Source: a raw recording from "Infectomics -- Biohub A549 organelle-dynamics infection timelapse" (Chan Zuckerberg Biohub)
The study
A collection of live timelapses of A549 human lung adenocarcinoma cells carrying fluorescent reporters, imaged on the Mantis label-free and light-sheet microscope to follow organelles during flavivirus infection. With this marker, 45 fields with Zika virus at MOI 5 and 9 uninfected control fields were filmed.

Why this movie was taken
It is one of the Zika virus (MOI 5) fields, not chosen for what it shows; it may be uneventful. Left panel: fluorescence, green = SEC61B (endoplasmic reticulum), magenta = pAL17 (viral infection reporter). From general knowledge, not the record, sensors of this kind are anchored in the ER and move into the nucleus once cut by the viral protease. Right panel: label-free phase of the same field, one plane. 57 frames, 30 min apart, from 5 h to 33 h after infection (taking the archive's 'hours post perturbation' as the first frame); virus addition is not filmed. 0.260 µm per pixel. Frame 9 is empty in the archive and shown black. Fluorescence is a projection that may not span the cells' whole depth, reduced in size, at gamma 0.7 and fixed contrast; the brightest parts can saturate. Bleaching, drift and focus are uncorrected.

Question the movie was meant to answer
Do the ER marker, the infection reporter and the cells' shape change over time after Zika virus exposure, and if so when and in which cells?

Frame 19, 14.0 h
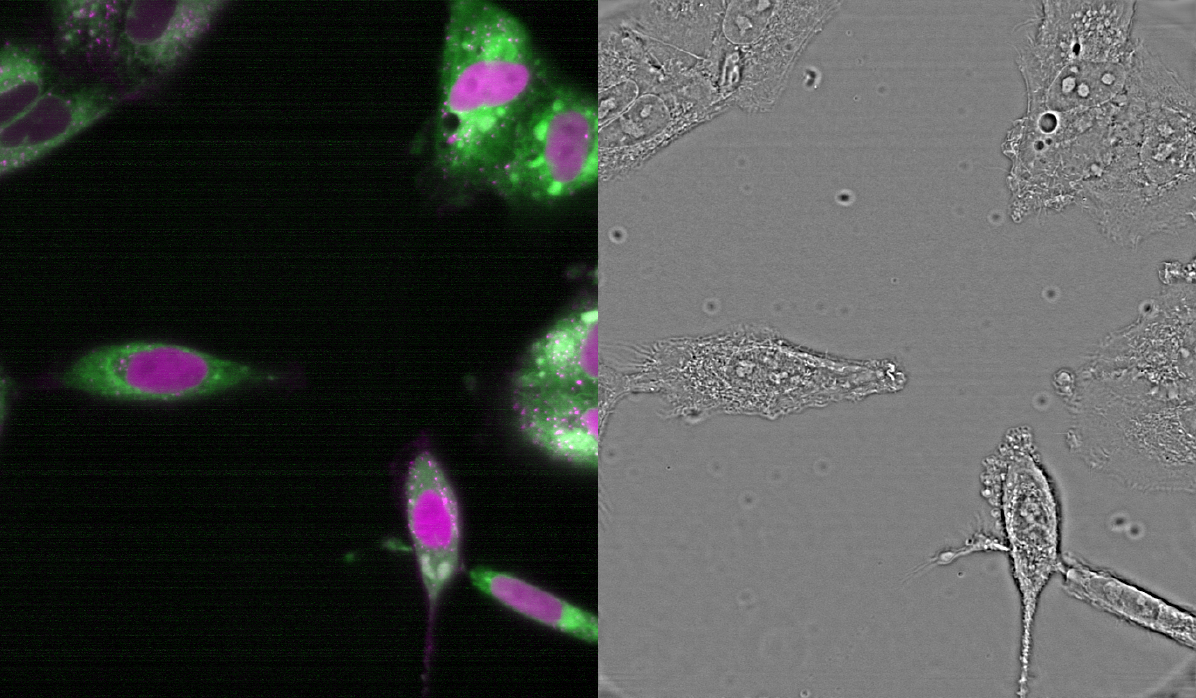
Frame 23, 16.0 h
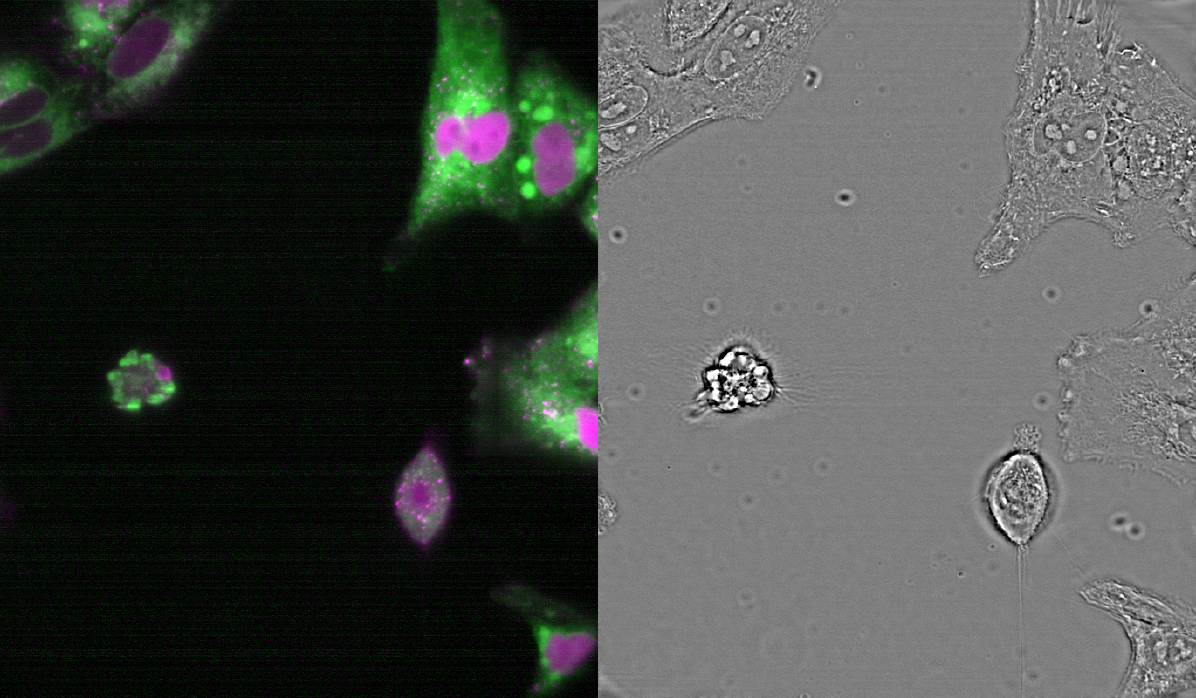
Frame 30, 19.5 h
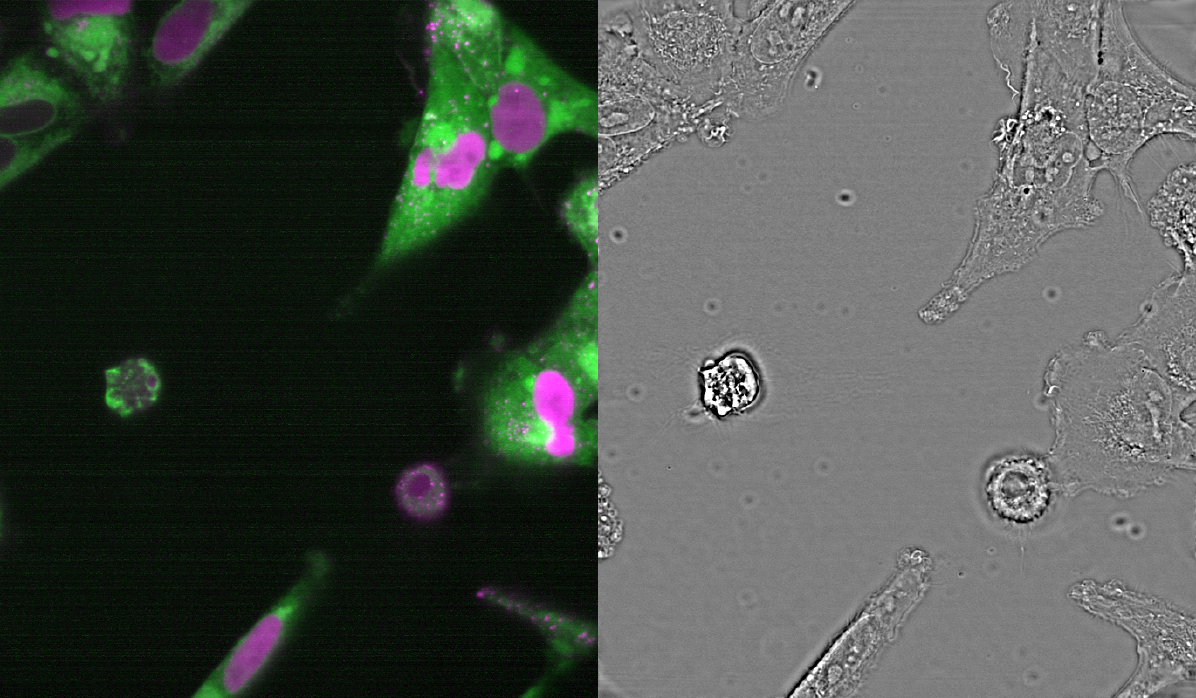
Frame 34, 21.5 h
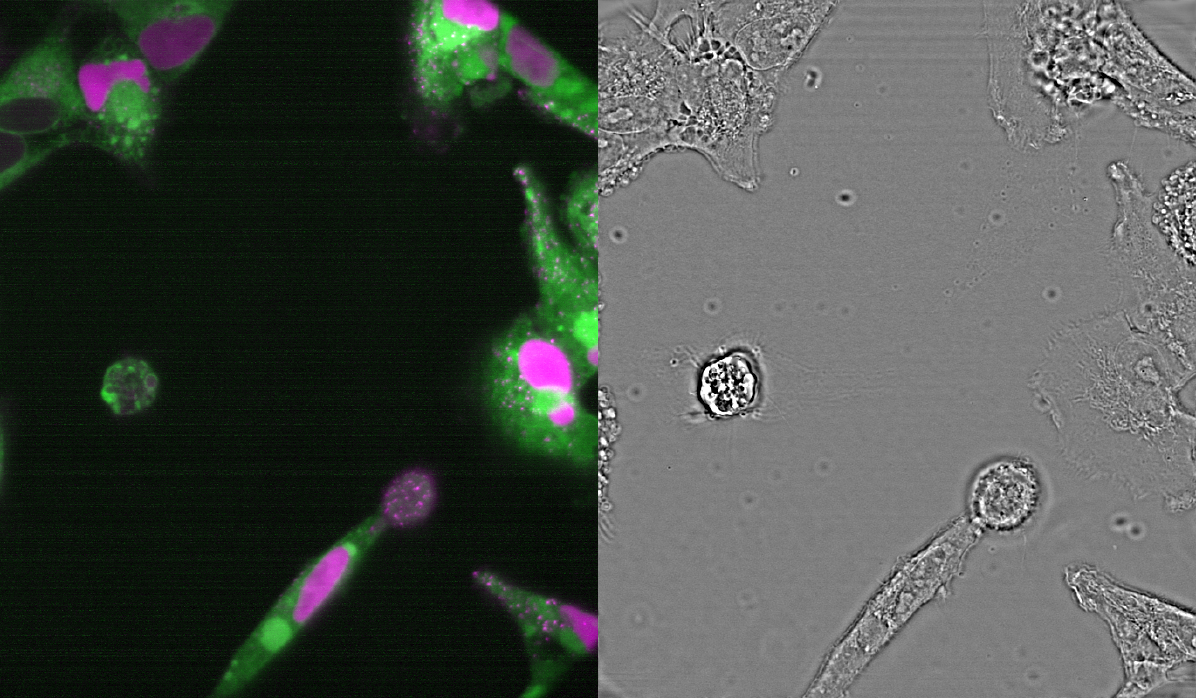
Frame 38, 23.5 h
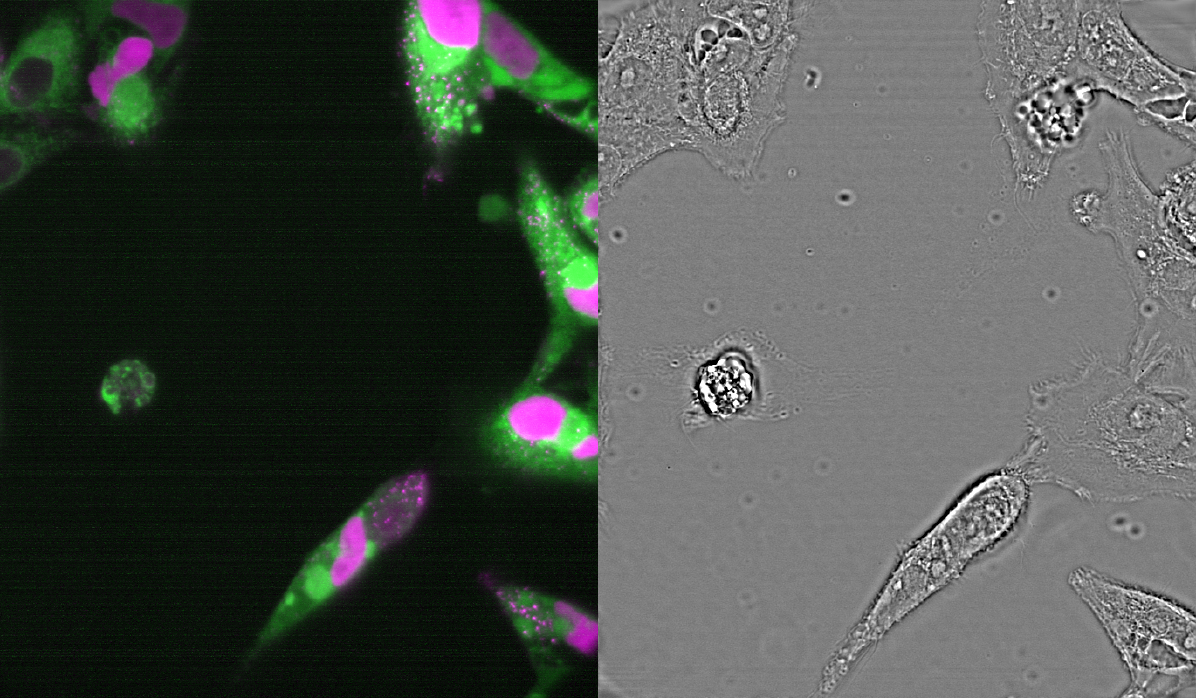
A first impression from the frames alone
A reporter-positive cell whose ER globules disappear and whose nuclear reporter falls while it survives. Frames: rounded SEC61B globules surround this nucleus from about 13 h and are most obvious at 14.5-19 h. They are no longer distinct by about 27 h. Nuclear pAL17 rises to about 16 h and then declines, and the cell stays attached to 33 h. The cell pressed against it keeps a saturated nucleus and a compact ER mass. Inference: this could be restricted or abortive infection, resolution of ER stress or ER-phagy of the globules, or fading of a bleaching reporter after protease activity slows. Uninfected nuclei also fade, so the globule loss is the more telling part. Overlap with the brighter neighbour could hide globules.

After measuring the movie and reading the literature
Infected cell's ER globules enlarge, then lose contrast
In one Zika-exposed lung cell, cut by the picture edge, bright balls of endoplasmic reticulum become fewer and larger, lose contrast against the cytoplasm and then partly return as one mass, and nothing in the movie shows that the cell is clearing the infection.

Said first: the tests that would separate recovery, ER-phagy and maturation (viral RNA or protein, ER-phagy markers, single planes, whole-cell totals) cannot be run on this movie, and the finding is one cell that is always cut by the frame.

The reader picked a Zika-exposed A549 cell that survives while its ER globules vanish and its nuclear infection reporter falls. The globules are real: they appear at about 12 h and are plain from 13.5 h. Bodies at least 1.5 times brighter than the cell's own cytoplasm number 4-7 up to 18.5 h, 3 at 20 h, 1-2 at 21.5-24.5 h and none at 26-27.5 h. A 22 um2 mass is present again at 33 h at the picture edge. The brightest-to-median ratio falls from 2.9 to 1.4 and climbs to 1.7, against about 1.3 in uninfected cells. By eye, bodies first become fewer and larger, then fade.

Several measurements limit this. Visible cytoplasm shrinks threefold between frames 31 and 34, where the count drops. The cytoplasmic median does not rise as globules fade, and the late mean is lower, so redistribution is not shown and removal is not excluded. Projection, thickness and cropping could produce part of the loss. They are unlikely to produce all of it: the ratio was already falling before the crop changed, and a fully visible B3 cell shows the same.

Nuclear pAL17 peaks at about 17 h and drops to 62%. Over matched frames this cell keeps 64-65%, uninfected nuclei about 70-81%, from 3-7 untracked nuclei per frame. Bleaching can explain much, perhaps not all. Cytoplasmic reporter falls further, so nucleus/cytoplasm rises from 2.6 to 12; uninfected cells sit below 1. In the B3 cell this ratio merely plateaus near 4. A largely cut, poorly replenished reporter is an inference.

In other fields, globules were seen in 4 of 4 Zika and 0 of 1 uninfected fields. Of two selected B3 cells, one lost contrast (2.1 to 1.3) and stayed attached; the other did not by this measure, lost peripheral globules by eye, and died. That single death argues against, but cannot rule out, globule loss marking survival.

No paper accompanies the archive. The main sequence is published: in Zika-infected HeLa cells, ER clusters carrying viral proteins grow, merge and mostly disappear as a central compartment forms. Only the late evening-out of the marker is left, in 2 of 3 selected cells. I rate this as largely known biology with a small open remainder; recovery is unsupported, not excluded.

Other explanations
1. Restricted or abortive infection, or recovery (about 10%). For: alive at 33 h; globule contrast close to uninfected; nuclear fall perhaps a little larger than uninfected over matched frames. Against: reporter nucleus/cytoplasm keeps rising in this cell; no reticular ER seen to return (by eye); mass re-appears; a B3 cell that lost peripheral globules by eye died. Note: in the B3 cell with measured loss the same ratio reached 4.2 by frame 24 and then stayed at 3.5-4.5, so a continuing rise is not general. Cleaved reporter may outlast the protease; not excluded.
2. ER-phagy or degradation of globules (about 10%). For: bright bodies go without a rise in the cytoplasmic median; late mean falls. Against: mean in the visible area steady to frame 46. Untested.
3. Bleaching alone explains globule fading (under 3%). Against: P98/median, unaffected by uniform bleaching, halves.
4. Cropping, overlap, thickness or projection explains most of it (about 15%; as a contributor, likely). For: visible area drops at frames 31-34; late mass at the field edge; nucleus squeezed. Against: ratio already falling at frames 25-31, before that drop; bodies on the side away from the neighbour fade in place at frames 38-44 while the neighbour stays crisp; a fully visible B3 cell shows it too.
5. Marker freed from membrane as a mechanism of the even signal (about 10%, overlaps the best explanation). Against: nuclear green/median shows no consistent rise (0.26-0.58).

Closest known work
Nearest: PMC10754076 (passages opened): live ZIKV-infected HeLa with an ER marker; multiple ER clusters within 20 h grow, merge and move to the nucleus; 'most RCs disappeared, and the central MRCs were established'; clusters carry NS1, NS2B, NS3, NS4B. Same: globules appear, enlarge and fall in number in single living infected cells. Differs: A549, SEC61B rather than RR-mNeonGreen, a protease reporter in the same cell, earlier timing. Left as new: only the late near-loss of contrast in still-attached cells (2 measured cells), not described in the passages read. Its captions suggest Figures 2 and 3 show merging (figures not viewed).
PMC9640912 (passages opened): ER-anchored protease-cut reporter in DENV-infected cells, nuclear from about 8 h and increasing, with rising ER signal; no globule loss or late fall in passages read.
PMC13517270 (passages opened): toroidal ZIKV ER compartment and NS3-driven look-alikes; no late dispersal in passages read.
PMC2737311 (not opened): organised smooth ER from overexpressed ER protein; ER aggregates need not be viral.

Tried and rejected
Whole-field nucleus detection mixed cell types and was sparse in the uninfected field; its foreground reporter medians fell to about 72% uninfected and about 40% in this field. Replaced by dark-hole nuclei, still 3-7 untracked per frame. P98/median missed the peripheral loss in B3 cell 1 because its central mass dominates. A round phase outline at the site of a faded green body is suggestive but was not measured, so not used. Searches for flavivirus ER-phagy and late compartment disassembly gave no matching live-cell result. An earlier draft said uninfected nuclei fade at least as much; over matched late frames that is not firm, and it is withdrawn.

